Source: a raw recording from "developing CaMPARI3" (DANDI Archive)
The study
CaMPARI is a fluorescent calcium sensor that violet light converts permanently from green to red while calcium is high. It also dims reversibly when it binds calcium, opposite in sign to GCaMP. The authors expressed CaMPARI1 and candidate variants in mice with viral vectors and compared them by two-photon imaging of the living visual cortex.

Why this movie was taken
It is one of many such recordings. Living mouse AAV V15 D5 (P60), local AAV injection of CaMPARI3 variant 15, visual cortex, 120 µm deep by the recording's name, 950 nm, 30 Hz, during visual stimulation (type and timing not stored). Left: fluorescence; a calcium rise darkens it. Right: same area, fall below each pixel's 85th percentile in this clip, in noise units (1 black, 16 white); a calcium rise lights up. Clip 0 to 59.6 s, 150 frames, each averaging 12 raw frames (first 1800 of 9640); smoothed in time (0.40 s) and space, more on the right. A 124x124 px crop of a 512x512 field, enlarged 3-fold, placed using the authors' traces, so not a random sample. Scale unknown; may be rotated or mirrored. Motion and bleaching are uncorrected; mottle is noise, and movement, bleaching, stray light or vessel shadows can show.

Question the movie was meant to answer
Does the sensor's fluorescence change during visual stimulation, and if so where, when and how reversibly?

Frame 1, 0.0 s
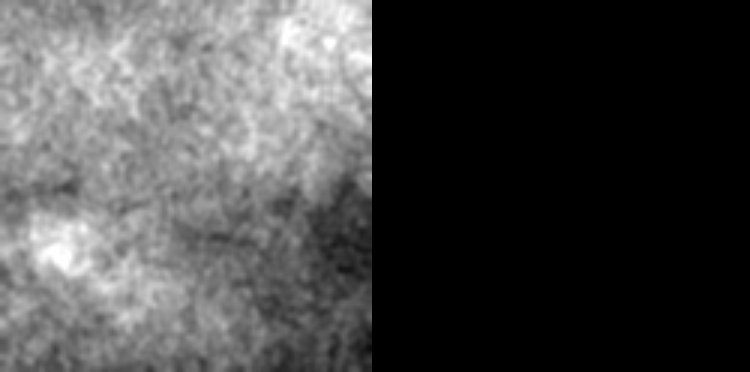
Neurons in the superficial mouse visual cortex, about 120 µm down and so probably near the layer 1 to layer 2/3 border, carry CaMPARI3 variant 15 in a dense mesh of dendrites, axons and some cell bodies. When visual input drives these cells to spike, calcium enters through voltage-gated channels, with NMDA receptors adding more at synapses. In CaMPARI sensors, calcium-loaded calmodulin binds its partner peptide and alters the chromophore's surroundings, dimming the green form (dimming by calcium: PMC9871923). Pumps and exchangers then clear the calcium, and brightness should recover. Permanent conversion needs violet light, which is not mentioned here, so the experiment tests this reversible dimming.

The tissue's calcium level cannot be read yet. The fall map is blank, but it compares each point with its own brightest moments, so freshly illuminated, unbleached sensor reads blank whatever its calcium. Sensor fluorescence is mostly diffuse, as expected of labelled neuropil, with one compact bright patch that is possibly a soma or a cluster of strongly expressing processes. The dim flank probably has less sensor or lies under a vessel; low brightness alone does not indicate activity.

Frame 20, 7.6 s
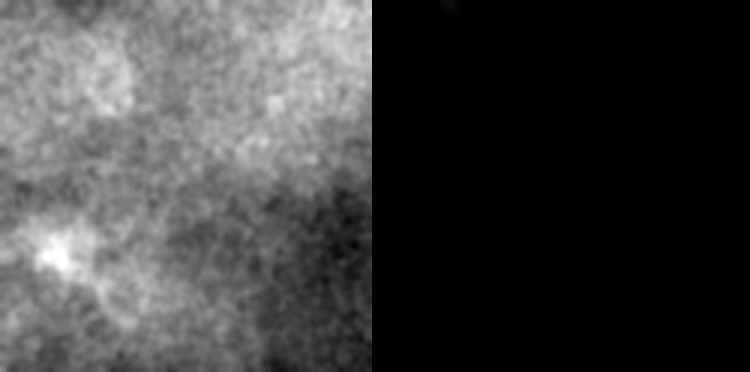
The neurons show no separate local calcium response in these first 7.6 s, though the tissue as a whole is not steady. Sensor brightness falls about 4% over the first 4 s, then levels off, as early bleaching or settling under the laser would produce, although a slow calcium change is not excluded. After about 7 s it starts down again everywhere, too late in the interval to interpret.

The blank fall map is no evidence of rest. These early frames are nearly all brighter than the reference each point is compared with, so moderate dimming could not appear. Sparse spikes could also go undetected, since small dimming in a few processes would be diluted by their densely labelled neighbours.

The cell layout is easier to read: a rounded body recurs from 2.4 s on the far side of the field from the bright patch, and a fainter, ring-like one lies beside that patch. These are probably somata, with sensor in the cytoplasm around a dimmer nucleus. Their clearer outlines more likely reflect lower noise or a small focus shift than activity.

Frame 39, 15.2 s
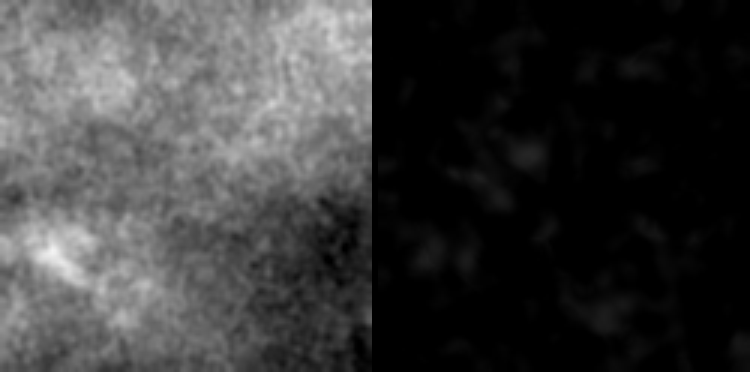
The neuropil now dims sharply and almost uniformly. Sensor brightness drops about 8% between 7.2 and 8.8 s, in the bright patch, the diffuse mesh and the dim flank by nearly the same fraction, then stays low until about 13 s and begins to recover. Shared synaptic drive loading many processes together would do this. A visual stimulus is a plausible source; vessel dilation or a change in illumination could also dim everything proportionally. The fall map understates the size because its reference lies below the earlier brightness.

One compact site near the dim flank goes further: it is about 10% dimmer than the surrounding change at 10.0 s, weaker by 12.8 s and nearly level by 14.0 s. It is probably a soma or thick dendrite loaded by a burst of spikes, although no cell outline is visible.

The bright patch follows separately. It begins to dim at about 12 s, is roughly 9% below the tissue trend at 13.2 to 13.6 s, and regains most of this by 15.2 s. The tissue hardly shifts sideways meanwhile, so a local calcium rise is the better reading. Its lateness could be a delayed or stimulus-offset response.

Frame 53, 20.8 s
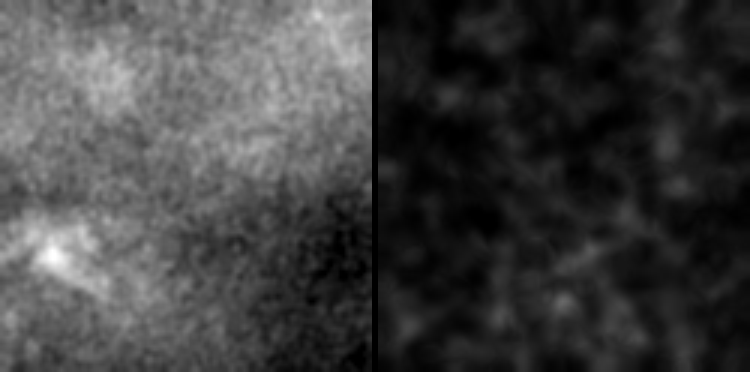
The neuropil recovers part of the first fall, then dims a second time. By 16.8 s sensor brightness has regained about two fifths of the loss and stops rising. The almost blank fall map therefore does not mean full recovery; bleaching, residual calcium or a lasting change in focus may hold the rest. Bleaching alone could not produce the part that returned.

The second fall is smaller and again shared. Weak dimming reappears from 18.4 to 18.8 s, is steepest at about 20.0 s, and takes roughly 4% of the brightness by 20.8 s. The steep part comes 12 s after the steep part of the first fall. A plausible cause is shared synaptic drive, visual or arousal-related, with calcium entry outpacing clearance for one to two seconds.

Near the dim flank, an elongated streak and a compact spot stand out by 20.8 s, both faintly present at 20.0 s. They could be an active dendrite and a small soma or process cut across, but neither has a matching cell outline. The bright patch falls less than its surroundings, so the response is not quite uniform.

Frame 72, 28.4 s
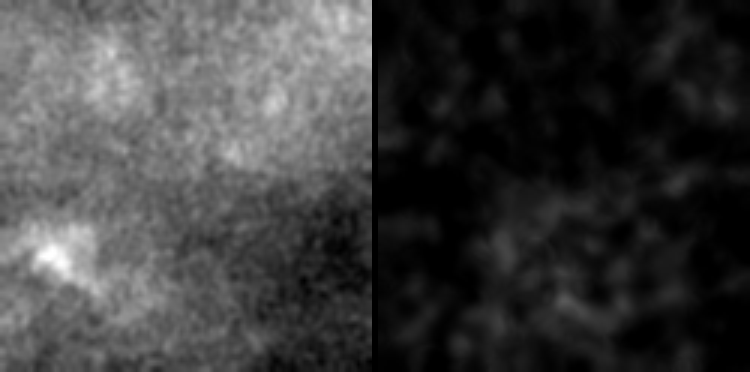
The neuropil stays loaded with calcium for about four seconds, then clears much of it quickly. Sensor brightness is flat and low from about 21 to 25 s, then rises within about 1.5 s, to 26.4 s, and holds. About half of the second fall is regained, so reversible dimming is again separable from a slow loss that bleaching could explain. The flat trough with an abrupt end suggests drive that is sustained and then stops, rather than one brief burst.

The rounded body on the far side, probably a soma, loses brightness from about 22 to 25 s, lies under a patch of the fall map at 23.2 s, and regains most of it by 26.0 to 28.4 s. It dims only a few percent beyond the tissue trend at most, so a cellular response is possible but not secure. The compact spot near the dim flank strengthens again at 24.8 s and lingers weakly to 28.4 s, so calcium may clear later there. The bright patch shows little fall.

The streak I called a possible dendrite does not keep its shape at 22.0 s, so that reading is now weaker.

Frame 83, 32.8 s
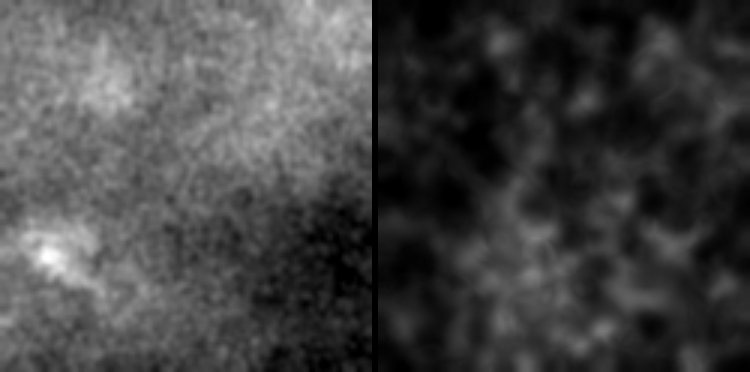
The neuropil stays nearly steady for about five seconds after its last recovery, then begins a third shared fall. Dimming is weak through 31.2 s, builds at 32.0 s and spreads across most of the tissue by 32.8 s, taking about 2.5% of the brightness in little over a second. A fresh round of synaptic drive could load many fine processes faster than they clear calcium.

The three falls are evenly spaced: each is steepest 12 s after the last, near 8, 20 and 32 s. Such regularity suits a programmed stimulus better than spontaneous arousal. In a related CaMPARI study of mouse visual cortex, gratings lasted 4 s and were followed by 4 or 8 s of gray (PMC9871923), and the longer version gives this cycle. The stimulus times are not stored, so this remains an inference.

The bright patch again falls less than its surroundings, so its processes may be less active or strong baseline fluorescence may hide their response. The rounded body on the far side shows no clear response of its own.

Weak dimming beside the dim flank never fully clears and keeps changing shape, which weakens my suggestion of slow clearance at one compact spot; bleaching or drift could contribute.

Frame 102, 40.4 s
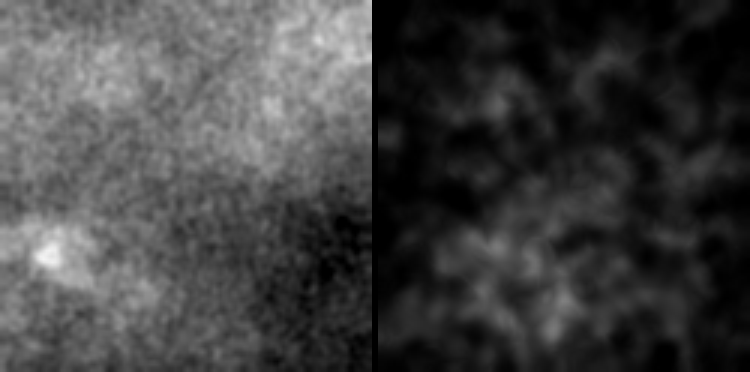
The neuropil sustains its third shared fall for about four seconds and then reverses nearly all of it. Sensor brightness stays low from 32.8 to 36.8 s and by 38.4 s is back close to its level before the fall. This argues against bleaching as the cause, and the plateau suggests continuing or repeated synaptic input that keeps entry matched to clearance. Its onset, duration and recovery match the second episode, 12 s earlier.

Dimming looks strongest between the bright patch and the dim flank. However, the tissue slides sideways by more than a cell-edge blur from about 33.6 to 36.4 s and returns as brightness recovers, so part of that pattern is displacement of steep edges. The broad fall is not explained by sideways movement. The tissue beyond the rounded body nears baseline by 38.0 to 39.2 s, while the responding region stays slightly dim.

Quiet spots ringed by dimming appear at two different places in that region, one nearer the bright patch at 35.6 s and one nearer the dim flank at 38.0 s. Neither matches a cell outline, and the second is within the noise. The bright patch falls little during the plateau but loses about 4% as the rest recovers.

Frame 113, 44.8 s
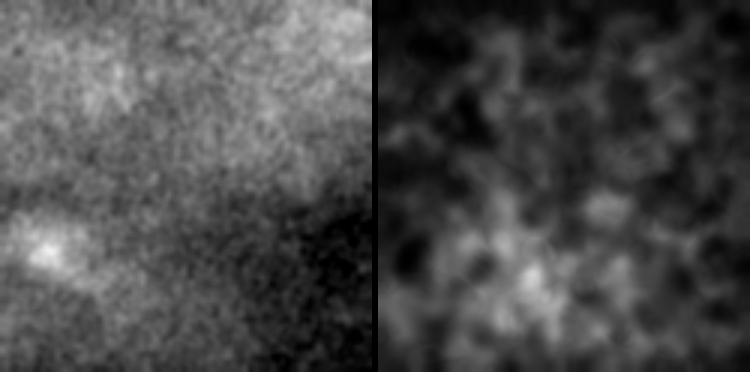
The neuropil begins a fourth shared fall at the end of this interval. Brightness drops from about 44.0 s, most steeply at 44.4 s, and by 44.8 s dimming spreads widely, strongest between the bright patch and the dim flank. Renewed synaptic drive reaching many processes together would explain both the breadth and the sub-second change. The bright patch falls with the rest this time, while also looking more blurred, so a focus shift could contribute.

Before this the tissue was not quiet. A smaller shared dip of about 1.5% came at 40.4 to 41.6 s and had mostly reversed by 43.2 s, a brief rise in drive that does not fit the main rhythm. During it, a small site dims most at 42.0 to 42.4 s and then fades. It lies where the compact spot stood out at 20.8 and 24.8 s, so one dendrite or small soma may be responding repeatedly, though no cell outline supports it.

The four large falls are now steepest near 8, 20, 32 and 44.4 s. A spacing this close to 12 s fits repeated stimuli better than slow arousal fluctuations.

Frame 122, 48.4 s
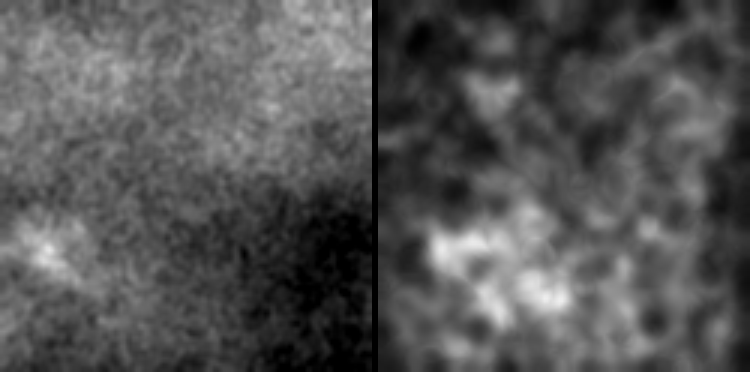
The neuropil sustains its fourth shared fall in two phases. Brightness is low by 45.6 s, eases slightly by 47.2 to 47.6 s, then drops again from 48.0 s across the whole tissue. A second round of synaptic drive before the first load cleared would explain this. The earlier episodes had no such second drop, so it is something added to the pattern.

The hot area at 45.6 to 46.4 s between the bright patch and the dim flank is partly movement. The tissue jumps sideways just as it appears, and the hot area shrinks when structures are followed in place. A ring-shaped body, probably a soma, sharpens beside the bright patch at 47.2 s, so a brief focus shift is also possible.

By 48.4 s dimming reaches the bright patch. Followed in place, its inner flank loses about 6% and its core about 4% from 47.2 s, against about 2% for the tissue as a whole. The patch may therefore be starting a response of its own.

The quiet spot nearest the bright patch persists, but the patch's displaced edge alone would produce much of its contrast. The soma seen at 47.2 s lies off it, so there is no good evidence that it is a cell.

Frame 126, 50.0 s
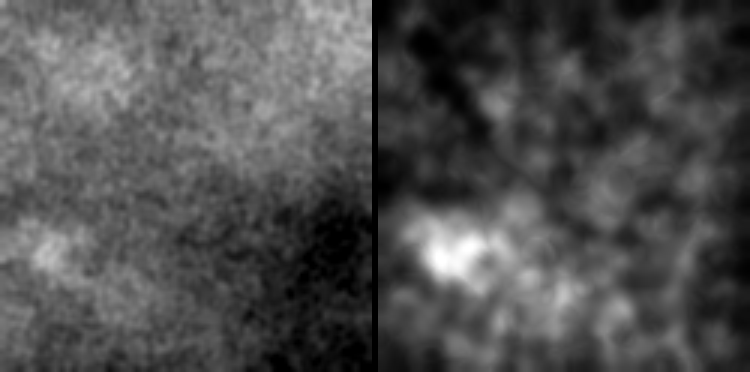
The neuropil starts clearing calcium while the bright patch loads further. Brightness across most tissue bottoms out at about 48.8 s and rises through 50.0 s, as expected once synaptic drive stops and pumps and exchangers outpace calcium entry. This recovery argues against bleaching as the main cause of the broad fall.

The bright patch goes the other way. Both its core and its inner flank keep dimming to 50.0 s, when they lie roughly 6% and 9% below the tissue trend, and in the fall map this merges into one strong compact spot. Continued spiking of a labelled soma, or of a cluster of processes, is the likely explanation. An earlier sideways displacement exaggerates the spot at the patch's inner edge, but the tissue barely moves while the patch deepens, and the fall remains when the patch is followed in place. The patch showed a similar separate dimming around 13 s, again just as a shared fall was ending, so a delayed or stimulus-offset response is possible.

The quiet spot beside the patch persists, but its rim is now lopsided, with the side facing the patch strongest, as the dimming patch and its displaced edge would produce.

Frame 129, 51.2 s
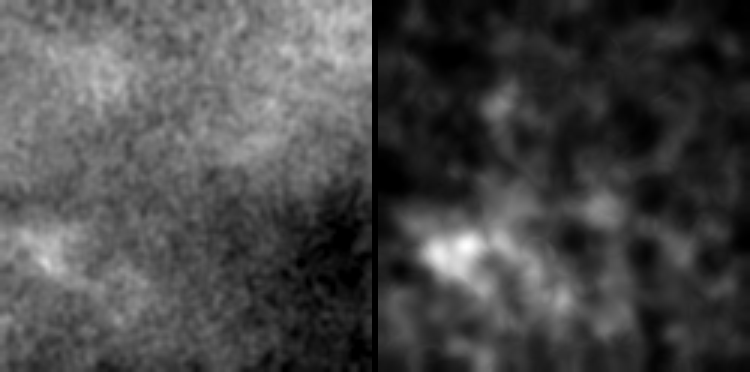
The neuropil keeps clearing calcium from the fourth episode, and recovery is most complete away from the bright patch. The fall map darkens steadily from 50.0 to 51.2 s, leaving near-baseline gaps between the sites that still dim. Synaptic drive has probably ended for most processes, with pumps and exchangers lowering calcium and the sensor brightening as it releases it.

The bright patch hardly recovers. Its core and inner flank stay at their lowest level through 51.2 s, about 7% and 10% below the tissue around them. The whole patch is affected and the tissue is almost stationary, so a persisting local calcium load fits better than movement at its edge, though a small change in depth could still contribute. Continued spiking or slower clearance would both fit.

A small site near the edge of the dim flank also outlasts its neighbours, standing out from 50.4 s and easing slightly by 51.2 s. It could be a dendrite or small soma, but no cell outline matches it, and its change is modest.

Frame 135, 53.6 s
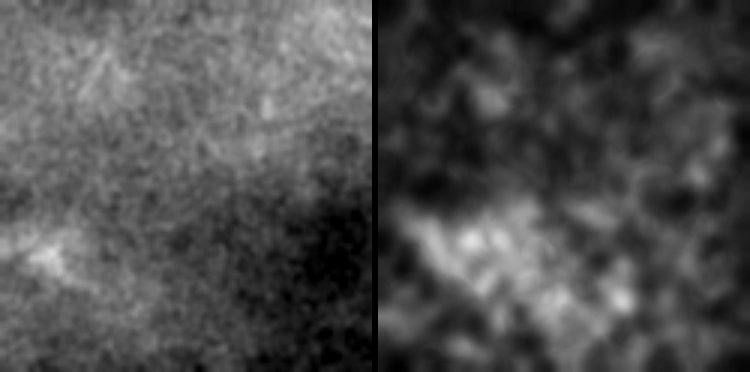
The bright patch now clears its calcium slowly while the neuropil dims a little again. The patch's inner flank lies about 10% below the tissue trend at 51.2 s, 7% at 52.4 s and 6% at 53.6 s, and its core recovers in parallel. This gradual return fits a local load being cleared over several seconds; the sideways position of the tissue changes little, so displacement does not explain it.

The new neuropil dip is small and shared. From about 52.4 s brightness falls by about 2% by 53.6 s, by similar amounts in the responding region and in tissue beyond it. The fall map makes it look confined because that region was already dimmer. Renewed synaptic drive could explain it, but it comes about 8 s after the fourth onset and so stands outside the 12 s rhythm; a brief change in arousal or a focus shift is as likely.

A small site near the dim flank emerges at 52.8 s and stands out by 53.6 s, possibly an active dendrite or small soma, though no outline matches it. The bright patch and fine processes on the far side look sharper by 53.6 s, so a focus shift may contribute.

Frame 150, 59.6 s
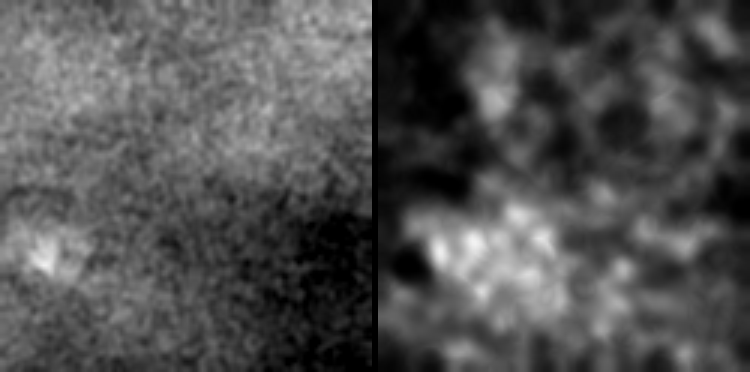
The neuropil dims only slightly more before the clip ends, and the bright patch recovers. Brightness rises a little to 56.0 s, then falls by about 1.4% from about 56.4 s and stays low. A fifth shared fall was due about then from the 12 s rhythm, but this one is much weaker than the others and no larger than off-rhythm dips, so it counts as doubtful. A less effective stimulus or adaptation could explain a weak response.

The bright patch's core, still about 4 to 5% below the tissue trend at 54.4 to 55.6 s, is back in line with the tissue by 59.6 s. Its second dimming was therefore reversible, as a calcium load should be. The patch is not spared from the slow loss: at 59.6 s it is about as far below its earlier brightness as the rest of the tissue, which is compatible with bleaching.

The tissue slides sideways again between 55.6 and 57.6 s. That accounts for the renewed dimming at the patch's inner flank at 56.8 to 58.4 s, which nearly vanishes when the patch is followed in place, and for the dark spot on its outer side. The same slide can explain most of the dimming beside the rounded body. The region between patch and dim flank keeps a residual loss of about 5%, unresolved between slow calcium, focus and drift.

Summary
Neurons of the superficial visual cortex carry CaMPARI3 variant 15 in dense neuropil and a few probable somata. Spiking and synaptic input should admit calcium, which dims the sensor; pumps and exchangers then clear it and brightness returns. Four shared falls spread over the whole field, steepest near 8, 20, 32 and 44.4 s. The first was largest (about 8%), the others about 2.5 to 4%. The first three held for about four to five seconds and recovered within a few more, the first by only about two fifths, the second by about half and the third almost fully. The fourth had a second drop at 48 s before recovering. A fifth, near 56 s, was doubtful. The bright patch dimmed separately at about 12 to 15 s and from 48 s, by roughly 7 to 9% beyond the tissue trend, and recovered both times, the second over several seconds. Overall brightness fell about 18%, fastest at the start, so bleaching or drift underlies the calcium signals. The blank fall map before 8 s follows from its reference and does not show rest.

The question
Yes for the fluorescence, and probably for the visual drive. It falls and recovers in the whole neuropil every 12 s, with a compact site near the dim flank adding about 10% at 10 s and the bright patch responding on its own. The spacing matches a protocol of 4 s gratings and 8 s of gray used in a related CaMPARI study (PMC9871923). Counted from the start of acquisition, another recording of this animal and recordings of CaMPARI1 mice from the same dataset show falls close to the same phase, and in some of these compact, cell-sized sites dim far more than their surroundings. That is hard to explain by arousal or by illumination alone. Stimulus times are still missing, and activity-independent GFP also dims in this cortex during gratings because of blood-volume changes (PMC12119086), so part of the broad fall may be vascular. Sideways drift of a few percent of the field width, partly coinciding with the falls, exaggerated the dimming between the bright patch and the dim flank, but sideways movement does not explain the whole-field falls.

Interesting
1. The 12 s rhythm is well supported for the first four falls, yet small dips near 41 and 53 s and the second drop at 48 s fall outside it. These could be spontaneous drive, arousal or vasomotion. Confidence in the rhythm is fairly high and in its visual origin moderate to high. Stimulus and pupil records and a calcium-insensitive reference dye would settle it.

2. The bright patch fell less than its surroundings in the second and third shared falls, and dimmed on its own as the first and fourth were ending, starting close to 12 and 48 s. If stimuli began near 8 and 44 s and lasted 4 s, these would be offset or delayed responses of one cell or cluster, seen in only some cycles. Confidence in the two local dimmings is good, because they survive when the patch is followed in place; the offset reading is a guess from two events. Repeated trials with known stimulus times would test it.

3. Quiet spots ringed by dimming appeared at two places, one from about 35 s onward beside the patch and another near the dim flank at 38 s. Most of the first one's contrast is what a displaced patch edge would produce, and the second is within noise, so neither is good evidence for a nucleus or vessel. Motion-corrected maps with nuclear and vessel labels would settle it.

